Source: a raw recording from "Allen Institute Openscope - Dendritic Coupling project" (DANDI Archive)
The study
The authors image two depths of visual cortex at once in awake, head-fixed mice free to run on a wheel, to ask whether coupling between apical dendrites and cell bodies depends on how well visual input matches predictions. Mice were habituated to visual patterns that were violated in later sessions.

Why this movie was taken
It is one excerpt of many recordings, not chosen for what it shows, and may be uneventful. Male mouse 631188 (Rbp4-Cre;Camk2a-tTA;Ai93, 150 days old), primary visual cortex; layer 5 pyramidal neurons express GCaMP6f (brighter when calcium rises). Left: nominal depth 5 µm, aimed at apical dendrites. Right: 298 µm, aimed at cell bodies. Bright cells can ghost at the same spot in the other panel. Gabor sequences ('rotate' block: four 0.3 s images, then 0.3 s blank, every 1.5 s) run throughout; pattern-violating sequences at 7.8-13.5, 27.3-30.0 and 43.9-44.4 s. Mean running speed is 0 cm/s throughout. The clip lasts 44.41 s (160 frames, about 0.28 s apart, each averaging 3 raw frames at 10.7 Hz), so fast events are blurred. Motion-corrected and denoised by the authors; contrast fixed separately per panel, gamma 0.7. Scale not recorded; picture may be rotated or mirrored.

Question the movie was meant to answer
Does calcium signal change in either plane, where and when, and does any change relate to the other plane or to regular versus pattern-violating sequences?

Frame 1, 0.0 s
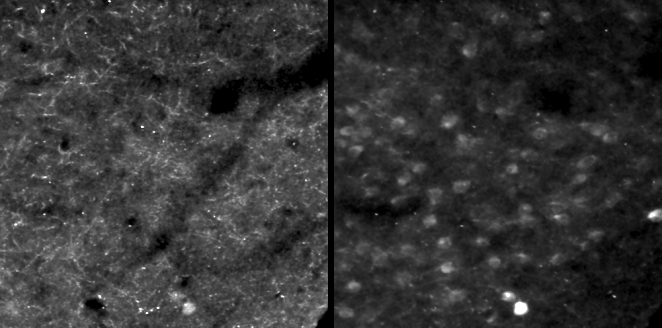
Layer 5 pyramidal neurons span cortical depth: their cell bodies lie deep, and each sends an apical dendrite up to branch into a tuft near the surface. In other work, basal and perisomatic inputs carry much of the feedforward visual drive, while the tuft receives feedback that may convey predictions. Back-propagating spikes and dendritic calcium spikes can link the two compartments. Spiking opens voltage-gated calcium channels, and GCaMP6f brightens as calcium enters, then fades over hundreds of milliseconds. The experiment asks whether violating a learned image sequence changes tuft activity, somatic activity or their coupling.

At this moment the mouse is still and most neurons appear to be near a low calcium level. The somata are dim, several with darker centres because the sensor is largely excluded from the nucleus, and the superficial plane holds a mesh of thin processes, probably tuft branches, with no branch standing out along its length. Blood vessels leave dark gaps in both planes. Two neighbouring somata and one at the tissue edge are much brighter; they may be active, or simply rich in sensor or calcium-loaded, which one frame cannot separate. The round spot in the dendritic plane matching the brightest soma is probably its ghost, not a superficial cell.

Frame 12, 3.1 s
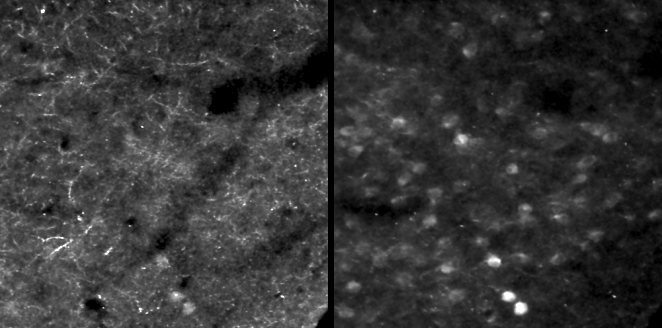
Layer 5 neurons fire sparsely and at different times during regular sequences, so this activity needs no pattern violation. Several somata brightened together at about 0.6 s and mostly faded by 1.1 s, consistent with brief spiking. The edge soma also dimmed by then, so its early brightness was activity, not just heavy sensor expression. The partner of the brightest soma rose by 0.6 s and stayed high. Another nearby lower soma flared strongly at 1.7-2.0 s, lost about half of that rise by 2.8 s and now begins to climb again, which points to a fresh burst rather than slow clearance alone. An upper soma lights up only now.

In the superficial plane, a scatter of short segments flares first, at 2.5-2.8 s, and is fading by 3.1 s with no clear somatic partner. A different group of neighbouring branches then brightens sharply along their lengths. They probably belong to one tuft invaded by a dendritic calcium spike or back-propagating spikes, although co-active tufts of several cells are possible. The lower soma's first burst at 2.0 s left these branches almost unchanged, so if they are its own, that burst did not invade them. The simultaneous rise now does not establish coupling, since no trunk links them. The round superficial spot matching the lower soma is probably its ghost.

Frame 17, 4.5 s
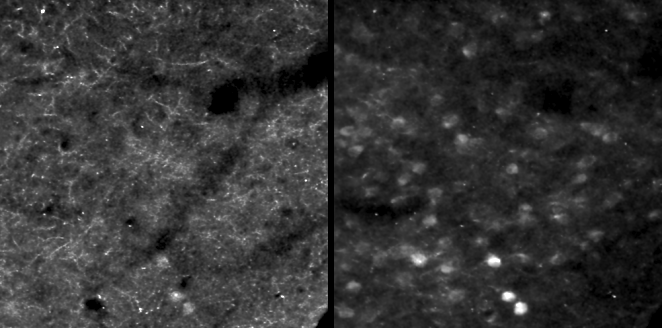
The tuft event now runs its full course. Calcium in the neighbouring superficial branches peaks at about 3.4-3.6 s, falls by 3.9 s and is almost back to the resting mesh by 4.2 s. That is compatible with one brief dendritic calcium spike or a short burst of back-propagating spikes followed by clearance. A separate branch near the large vessel and a small cluster at the tissue's far edge also flare at 3.4-3.6 s, so more than one tuft, or distant parts of a wide one, may be involved.

Two somata peak in the same window. One fades by 3.9 s, while the lower soma stays bright, and a thin process beside it, probably a basal dendrite, brightens too. Either cell could own active branches, but timing alone cannot show it. Faint streaks among the somata at 3.4 s match the tuft's position, so they are probably its ghost.

Another soma then brightens from about 4.2 s without an obvious tuft flare, during regular sequences; its tuft may be silent or outside the imaged plane.

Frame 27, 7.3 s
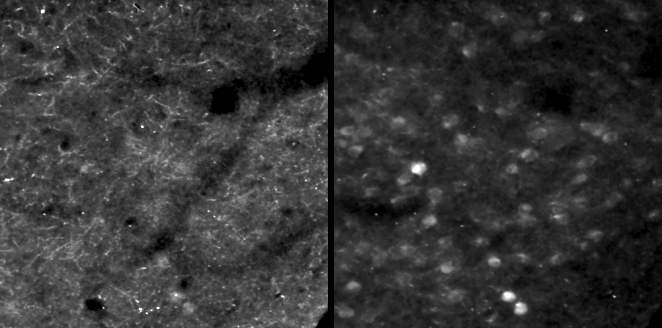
Layer 5 somata keep taking turns, each with its own brief calcium transient, as expected when sparse spiking passes among cells with different inputs. The soma that lit up at 4.2 s is nearly dim by 5.0 s. A second soma then peaks and fades over about a second, a third beside the deep vessel flares at 6.1-6.4 s and has largely cleared by 6.7 s, and a fourth is strongly lit at 7.3 s, with weaker rises in a few others. The lower soma from the earlier tuft event dims only gradually, which favours slow calcium clearance over continued firing. In the bright pair, one cell stays high with small renewed rises, while the other, the brightest at the start, sinks steadily.

No tuft lights up along its branches. Instead, a string of beads near the lower edge grows brighter from 6.4 s, and a short segment at the side edge appears at 7.0-7.3 s. The beading suggests axonal boutons, though spiny dendrite is possible. The faint round superficial patch matching the newest soma is probably its ghost. All this precedes the first violation at 7.8 s.

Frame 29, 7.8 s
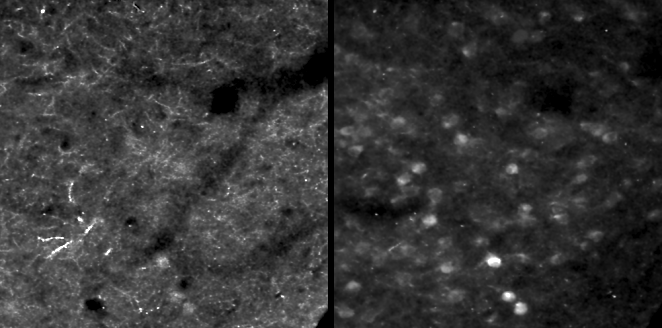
The same dendritic branches that lit up at 3.1-3.9 s are flooded with calcium a second time. Barely raised at 7.5 s, they are sharply lit at 7.8 s in the same pattern over several separate lengths, so calcium rose within about a frame. That fits invasion by a dendritic calcium spike or a burst of back-propagating spikes better than input to one local spot. Their joint return strengthens the case that they form one tuft. The branch by the large vessel and the cluster at the far edge, lit in the first event, stay dark now, so they probably belong to other cells.

The lower soma active in the first event brightens strongly in the same frame, and a fine process beside it lights up. It is the only soma to rise strongly in both events, which makes it the best candidate parent; two coincidences and no visible trunk cannot prove it. In other work on this area, nearly all tuft events accompanied a somatic event (PMC6974354). The faint streak among the somata is probably the tuft's ghost.

Meanwhile the strongly lit soma of 7.3 s fades over half a second and another soma rises modestly. The flare falls at the nominal start of the first violation, too early to credit it, especially since the first event occurred during regular sequences.

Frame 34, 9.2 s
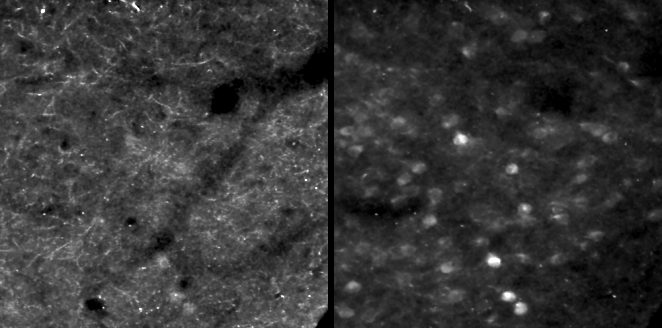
The tuft event ends while the soma paired with it stays loaded with calcium. The neighbouring branches stay bright through 8.1 s, fade at 8.4 s and rejoin the resting mesh by 8.7 s. The lower soma peaks at 8.1 s, lighting thin processes on both sides that are probably basal dendrites, then declines only slowly. Thin dendrites clear calcium faster than a soma because they have more membrane per volume, and slower somatic kinetics were seen in other layer 5 work (PMC6974354), so the mismatch does not require separate cells or continued somatic firing. It also leaves their link unproven.

Around 0.6 s then passes with little new activity. If, as in a related dataset (PMC10192216), only the fourth image of a sequence breaks the pattern, the first unexpected image came at about 8.7 s. At 9.2 s an upper soma, apparently the one that flared at 3.4 s, jumps in brightness within one frame, a second rises modestly, and one of the bright lower pair, which had been fading, begins to regain calcium. A short superficial segment at the tissue edge flares too; the matching streak in the deep plane is probably its ghost. These sparse events resemble those before the violation, so no violation response is evident yet.

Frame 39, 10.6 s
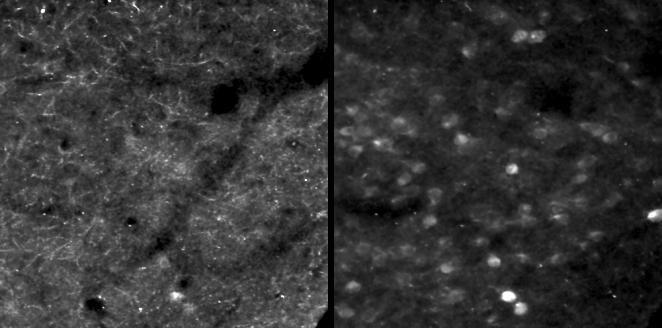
Several layer 5 neurons now fire in turn, and two small sets of superficial processes are active alongside them. At 9.5 s a soma at the tissue's side edge and one of an adjacent upper pair jump in calcium. The edge cell is nearly dim by 10.3 s, while the upper cell declines more slowly. Its neighbour brightens only at 10.6 s, so even adjacent cells are driven about a second apart. One of the bright lower pair refills strongly over 9.2-9.8 s, which shows renewed firing in that cell. A soma at the opposite edge lights strongly from 10.3 s and another small one at 10.6 s; the soma that jumped at 9.2 s fades.

The superficial segment at the tissue edge stays bright until 10.1 s and fades by 10.6 s. A compact, beaded cluster elsewhere flares at 9.5-9.8 s and is almost gone by 10.1 s. It has no matching deep signal, so it is probably real local dendritic or axonal calcium, not a ghost. It overlaps the first two somatic rises, but nothing links them. This is the densest group of somatic events since the violation began, and it may reflect it, yet the movie's first two seconds held a similar burst during regular sequences.

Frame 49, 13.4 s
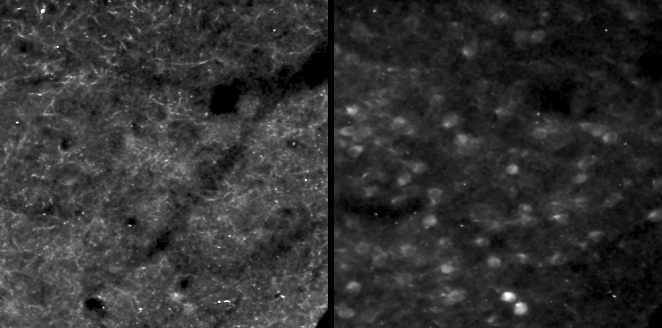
The layer 5 population quiets through the rest of the violation period, with strong bursts giving way to small renewed rises. The upper adjacent pair fades from 11.2 s and is nearly dim by 12.6 s, although the two cells had brightened about a second apart. The edge soma loses most of its signal before 11.5 s, and the lower soma from the tuft events sinks slowly. In these cells the smooth decline suggests buffering and extrusion outpacing calcium entry. Others add a little calcium at 11.4-12.3 s: a central soma, two near the side edges and the dimmer of the bright lower pair all rise modestly. The other cell of that pair holds high until about 12.6 s, which suggests it is still firing, and only then falls.

The remaining new signals are small: a spot beside a lower soma, perhaps a dendrite, flares at 12.8 s, and the side-edge soma rises again at 13.4 s. Superficially, a lone punctum lights by 12.6 s and persists, and a short beaded row near the lower edge is bright at 13.4 s, probably boutons or a spiny branch segment. No broad tuft event appears, so the rest of this violation shows no sustained response in either plane.

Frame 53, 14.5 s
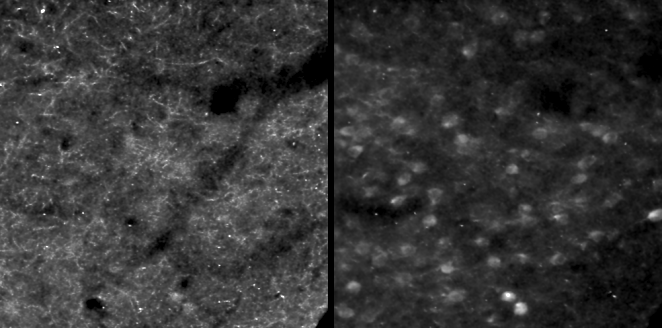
Two layer 5 neurons fire again after about a second in which the population added little calcium, now that regular sequences have nominally resumed (from 13.5 s). The soma at the tissue edge that flared at 10.3 s, moderately lit through 14.2 s, jumps at 14.5 s, and so does an elongated soma or process at the border of the deep vessel. Such one-frame rises fit short spike bursts. Their synchrony may reflect shared input or chance, and a single event a second after the violation cannot be called a rebound or a response to regular images.

The soma that rose modestly at 13.4 s fades by 14.0 s, so its event was brief. The brighter cell of the lower pair keeps losing calcium, as expected once its long firing period stops. In the superficial plane, the short beaded row dims by 14.0 s as another scatter of puncta nearby brightens. These are small, local signals, probably different boutons or spiny segments taking turns. No tuft branches light up with the two deep cells, so any dendritic calcium rise in them is either too weak to see or outside the imaged plane.

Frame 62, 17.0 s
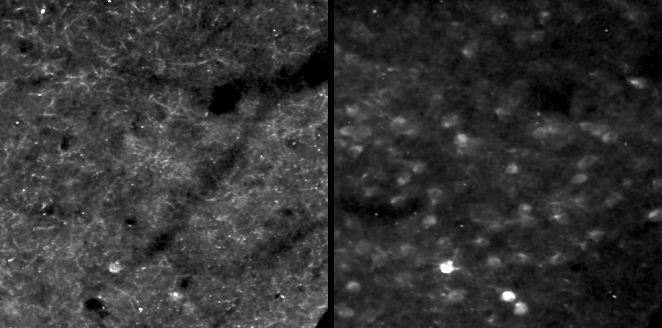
Layer 5 neurons again fire in turn during regular sequences, so this activity needs no violation. The tissue-edge soma peaks at 14.8 s and then clears steadily, while an upper soma, apparently the one active at 9.2 s, climbs over two frames to a peak at 15.4 s and declines more slowly. A neighbour pressed against it rises only at 16.8 s, too late to be spillover from that peak. The spot beside a lower soma that flared at 12.8 s flares again at 15.4-15.6 s, probably a dendrite or a small part of another cell.

From 16.8 s a lower soma that had been quiet, a different cell from the one paired with both tuft events, brightens, and at 17.0 s it is intensely lit along with its basal process, while one of the bright lower pair gains calcium anew. Yet no tuft branches light up; the two round superficial patches are probably ghosts. Strong somatic firing therefore need not produce a visible tuft event. In other work about 40% of somatic transients in these neurons fade before the distal tuft (PMC6974354), though this cell's tuft may also lie outside the imaged field. Conversely, short superficial segments flare alone at 15.6 and 16.2 s, and several separate puncta beyond the large vessel flare together at 15.9 s. These may be local branch calcium, boutons or tufts of cells outside the deep field.

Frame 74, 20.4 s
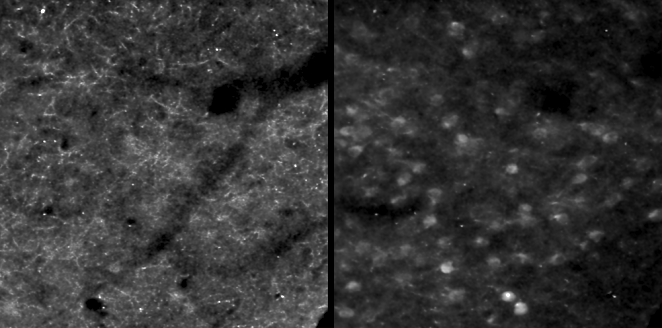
The layer 5 population now mostly clears calcium, with only brief firing in a few cells and no tuft event. The intensely loaded lower soma holds through 17.6 s and falls quickly by 18.2 s, its basal process fading with it. It then declines slowly, as expected once spiking stops and buffering and extrusion take over. The brighter cell of the lower pair dips at 17.9 s and rises again by 18.7 s before sinking, so it probably fired a further burst.

Each round superficial patch dims in step with its matching soma, which strengthens the ghost reading and leaves no sign of tuft calcium from that strong somatic event.

An upper soma flares at 17.3-17.6 s and is dim by 18.2 s, the tissue-edge soma fires again from 17.6 s and fades by 19.3 s, a central soma flares briefly at 20.1 s, and another near the top margin rises at 20.4 s. Superficially, only puncta brighten. The beaded row near the lower edge that lit at 13.4 s lights again at 19.3-19.5 s, a few spots near the tissue edge flare at 19.0-19.3 s, and the puncta beyond the large vessel that flared together at 15.9 s do so again by 20.4 s. Repeated activation of the same separate spots fits boutons on one axon. All this occurs during regular sequences.

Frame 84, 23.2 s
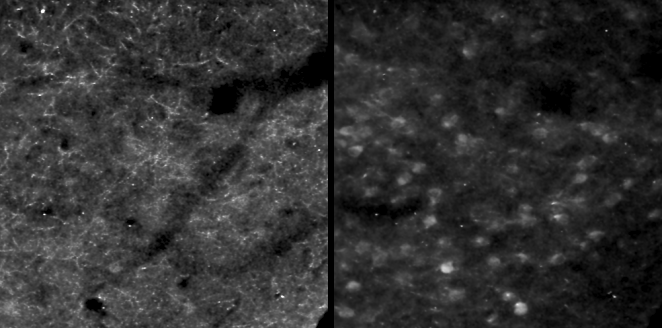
A layer 5 neuron and a group of superficial branches gain calcium together once more, during regular sequences. From 21.5 s, peaking at 21.8 s, the lower soma that was intensely bright at 17.0 s flares with its basal process, while beaded branches between the large vessel and the tissue edge light up. The branches are nearly back in the mesh by 22.3 s, whereas the soma stays loaded and declines slowly. This is a second pairing, not a repeat of the first: neither the soma nor the branches are those of the events at 3.1 and 7.8 s. The same soma flared at least as strongly at 17.0 s without these branches. If they are its own, only some of its bursts engage the tuft, as expected when low-frequency spikes fade along the dendrite and fast bursts invade it. A different parent cell or chance overlap remains possible, since a soma near the opposite edge is also active then. The round superficial patch matching the lower soma is probably its ghost.

Other firing stays brief. A soma below the deep vessel and one toward the opposite edge flare at 20.9 s and largely clear by 21.2 s; the latter rises again at 22.0 s, and an upper soma or nearby process flares at 22.0-22.3 s. Short superficial segments light singly, while the brightest pair keeps losing calcium.

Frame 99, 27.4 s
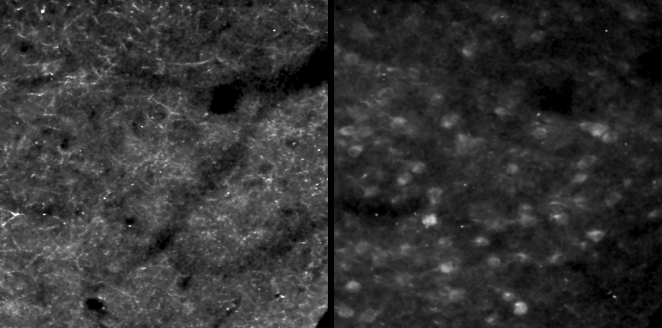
Layer 5 neurons keep firing in brief, staggered bursts, and several gain calcium together just as the second violation nominally begins. During regular sequences, a lower soma and one above it flare together at 24.6 s. Both have lost most of that signal by 25.1 s, so their bursts were short, while a soma above the deep vessel rises modestly and then fades. The lower soma that flared at 17.0 and 21.8 s, meanwhile, only clears calcium slowly.

Superficially, a compact set of segments near the tissue corner flares at 24.0 s and is gone by 24.6 s, without an evident somatic partner. The small superficial spot at 24.6 s matches the brightest soma and is probably its ghost.

At 27.4 s the soma below the deep vessel jumps in calcium, the upper adjacent somata and another lower cell rise, and a short forked process lights up at the tissue edge, probably a dendritic branch. This is about 0.1 s after the nominal start of the violation at 27.3 s, too close to credit it with these events, and no broad tuft joins in.

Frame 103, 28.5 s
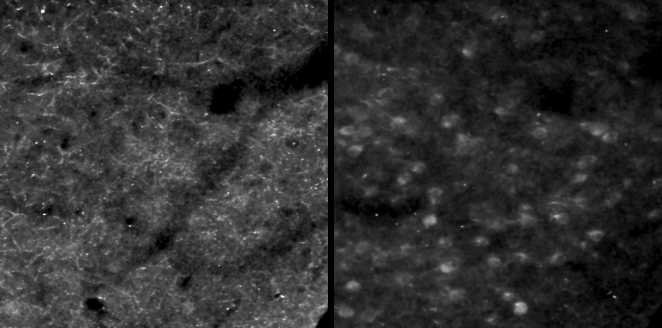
The layer 5 neurons that fired around the start of the second violation now clear their calcium, and few if any others take over. The soma below the deep vessel and the upper adjacent somata gain a little more calcium at 27.7 s, so their spiking probably continued into that frame. They drop sharply by 27.9 s and then decline more slowly, while a lower soma near the opposite side dims in step.

The forked superficial process also stays bright through 27.7 s, is only a faint trace at 27.9 s and has rejoined the mesh by 28.2 s. Its short lifetime fits a brief event in a thin dendritic branch, and its timing overlaps the somatic bursts, but nothing shows which cell owns it.

By 28.5 s the four images of the first violating sequence have nominally been shown, yet neither plane shows a clear new rise. The shared burst at its onset resembles those during regular sequences, so no violation response is evident yet.

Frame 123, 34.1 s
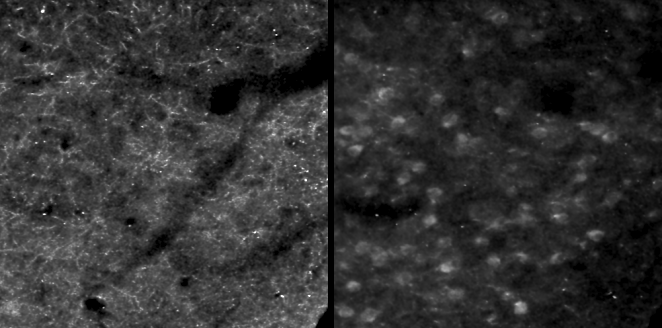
The second violation period ends at 30.0 s with a few modest, staggered deep rises and no broad tuft event. A soma at the upper margin brightens at 29.0 s, the tissue-edge soma and a small cell at the opposite edge at 29.6-29.9 s, and a thin process among the somata, probably a dendrite, flares at 29.9 s. Such scattered rises resemble firing during regular sequences.

More than a second into the regular sequences that follow, at least five somata gain calcium within about half a second. A lower soma near the tissue edge and a small cell wedged among upper somata rise at 31.3 s, two upper somata at 31.6-31.8 s, and a soma toward the opposite side peaks at 31.8 s; most have largely faded by 32.4 s. A loose burst like this thus needs no violation at that moment. A short process beside the upper adjacent somata lights at 33.0-33.2 s, and an upper soma rises at 34.1 s. Meanwhile, the soma below the deep vessel mostly clears calcium.

Superficially, puncta near the tissue edge and a string of beads near the lower edge, apparently the one active at 6.4 s, brighten at 31.3 s. The edge puncta weaken and are joined or replaced by neighbours by 33.2-34.1 s, while puncta beyond the large vessel begin a slow rise. Separate spots without continuous lit branches favour axonal boutons, perhaps from layer 5 axons in layer 1, though spines remain possible.

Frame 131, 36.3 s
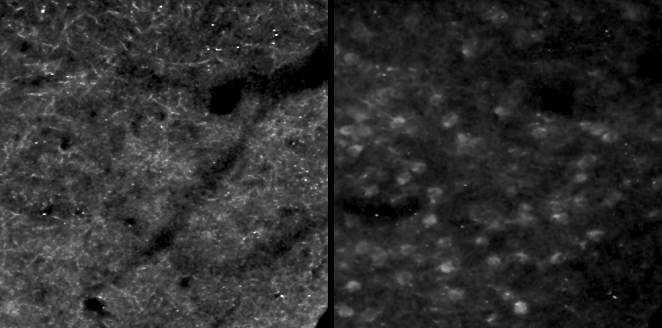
Layer 5 somata mostly clear calcium over these two seconds of regular sequences, while small superficial structures supply most of the new activity. The upper soma that rose at 34.1 s is already dimmer at 34.4 s and close to its neighbours' level by 34.9 s, so its burst was short. No other soma shows a comparable jump, and no tuft lights along its branches.

Near the tissue edge, a single superficial punctum flares at 35.2-35.5 s and mostly fades by 36.0-36.3 s, while the bright puncta around it stay steady or decline slowly. One spot brightening alone could be a spine receiving input, a single bouton or a process crossing the plane. Beyond the large vessel, by contrast, several well-separated puncta climb together, and they are brightest near the end of this interval. They include the spots that flared together at 15.9 and 20.4 s, so they may be boutons on one axon firing repeatedly, although spines or a beaded dendrite remain possible. Their slow climb, over seconds, would need sustained firing or a small focal shift. No matching somatic rise points to a parent cell, which may lie outside the deep field.

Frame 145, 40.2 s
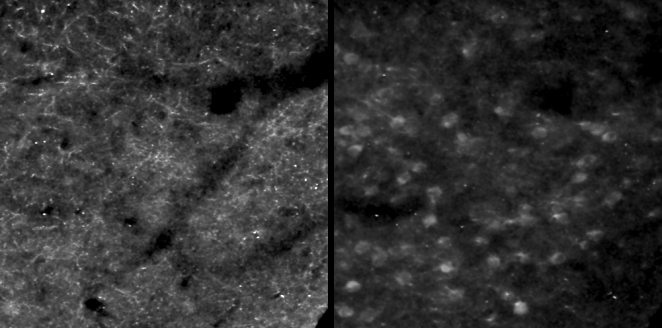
Layer 5 neurons stay mostly quiet through these regular sequences, with firing confined to a few cells. A soma just above the deep vessel gains calcium at 38.3 s and is back near its neighbours by 38.8-39.1 s, so it probably fired few spikes. By then a lower soma at the side of the field, apparently the one active at 31.3 s, has brightened strongly. It falls by 39.4 s, rises again at 39.7 s and is clearly dimmer by 40.2 s, consistent with two bursts about a second apart, each followed by buffering and extrusion. Two or three other cells show only small, brief rises at 37.4-38.0 s. The brightest lower cell stays nearly steady.

No superficial branches light along their lengths with these bursts, so any tuft calcium is too weak to see or outside the imaged plane. The puncta beyond the large vessel, bright together at 36.3-37 s, fade together by about 39 s, which again fits one shared source such as a single axon. Elsewhere several separate spots, some near the tissue edge, strengthen by 40.2 s. These sites, probably boutons, thus change independently of the visible somatic bursts, and neither plane shows activity needing a pattern violation.

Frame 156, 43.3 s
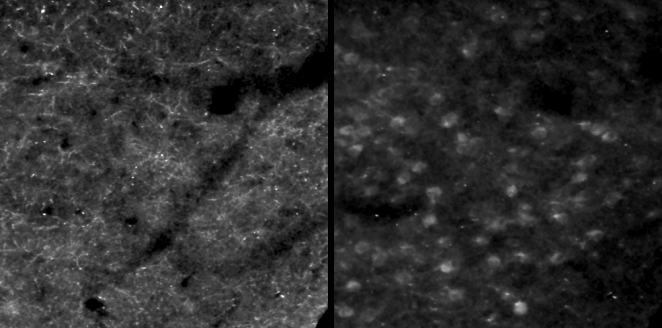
Layer 5 neurons remain mostly quiet in these last regular sequences before the third violation at 43.9 s, with small, staggered calcium rises and two clear somatic bursts. The upper cell of the pair beside the deep vessel gains a little calcium by 41.3-42.2 s and is fading by 42.7 s, which suggests few spikes. A small process near the dark gap at the other side, apparently the one lit at 33.0-33.2 s, flares at 41.0-41.3 s and soon weakens, probably a dendrite. An upper soma flares at 42.4 s and has mostly cleared by 43.0 s. Then a soma barely visible at 42.7 s brightens at 43.0 s and is distinctly lit at 43.3 s. It began firing almost a second before the violation, so it cannot be a response to it.

Superficially, several spots near the tissue edge lose most of their signal by 42.7-43.3 s. The puncta beyond the large vessel that were bright together at about 36-37 s brighten together again around 41.9-42.2 s and fade. Repeated joint activation of these separate spots favours boutons on one axon, though spines remain possible. No tuft branches light up with the somatic bursts, so nothing here shows coupling between the planes.

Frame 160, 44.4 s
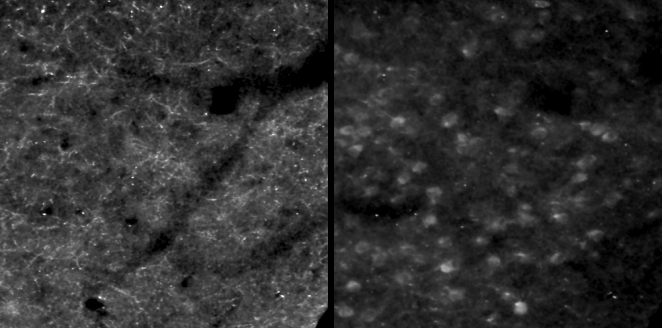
The last clear layer 5 burst ends before the third violation begins. The soma lit at 43.3 s loses most of its calcium signal by 43.6 s and nearly matches its surroundings by 43.9 s, so it probably fired only a few spikes. Other somata hold steady, including the brightest lower cell. At 44.4 s a soma at the upper tissue margin brightens within one frame, about half a second into the violating sequence. If only the fourth image breaks the pattern, as in a related dataset (PMC10192216), no unexpected image has yet appeared. One cell in one final frame cannot be told from the scattered firing seen throughout, and the clip stops before the sequence ends.

Superficially, a few puncta fade and no tuft branches light up.

Across the clip, sparse somatic bursts and occasional tuft events occur during regular sequences too, and neither plane shows a clear violation response. One lower soma flared with the same superficial branches twice but also fired at 2.0 s almost without them; a second flared with other branches at 21.8 s but fired at 17.0 s without them. Coupling that engages only some bursts is therefore possible but unproven.

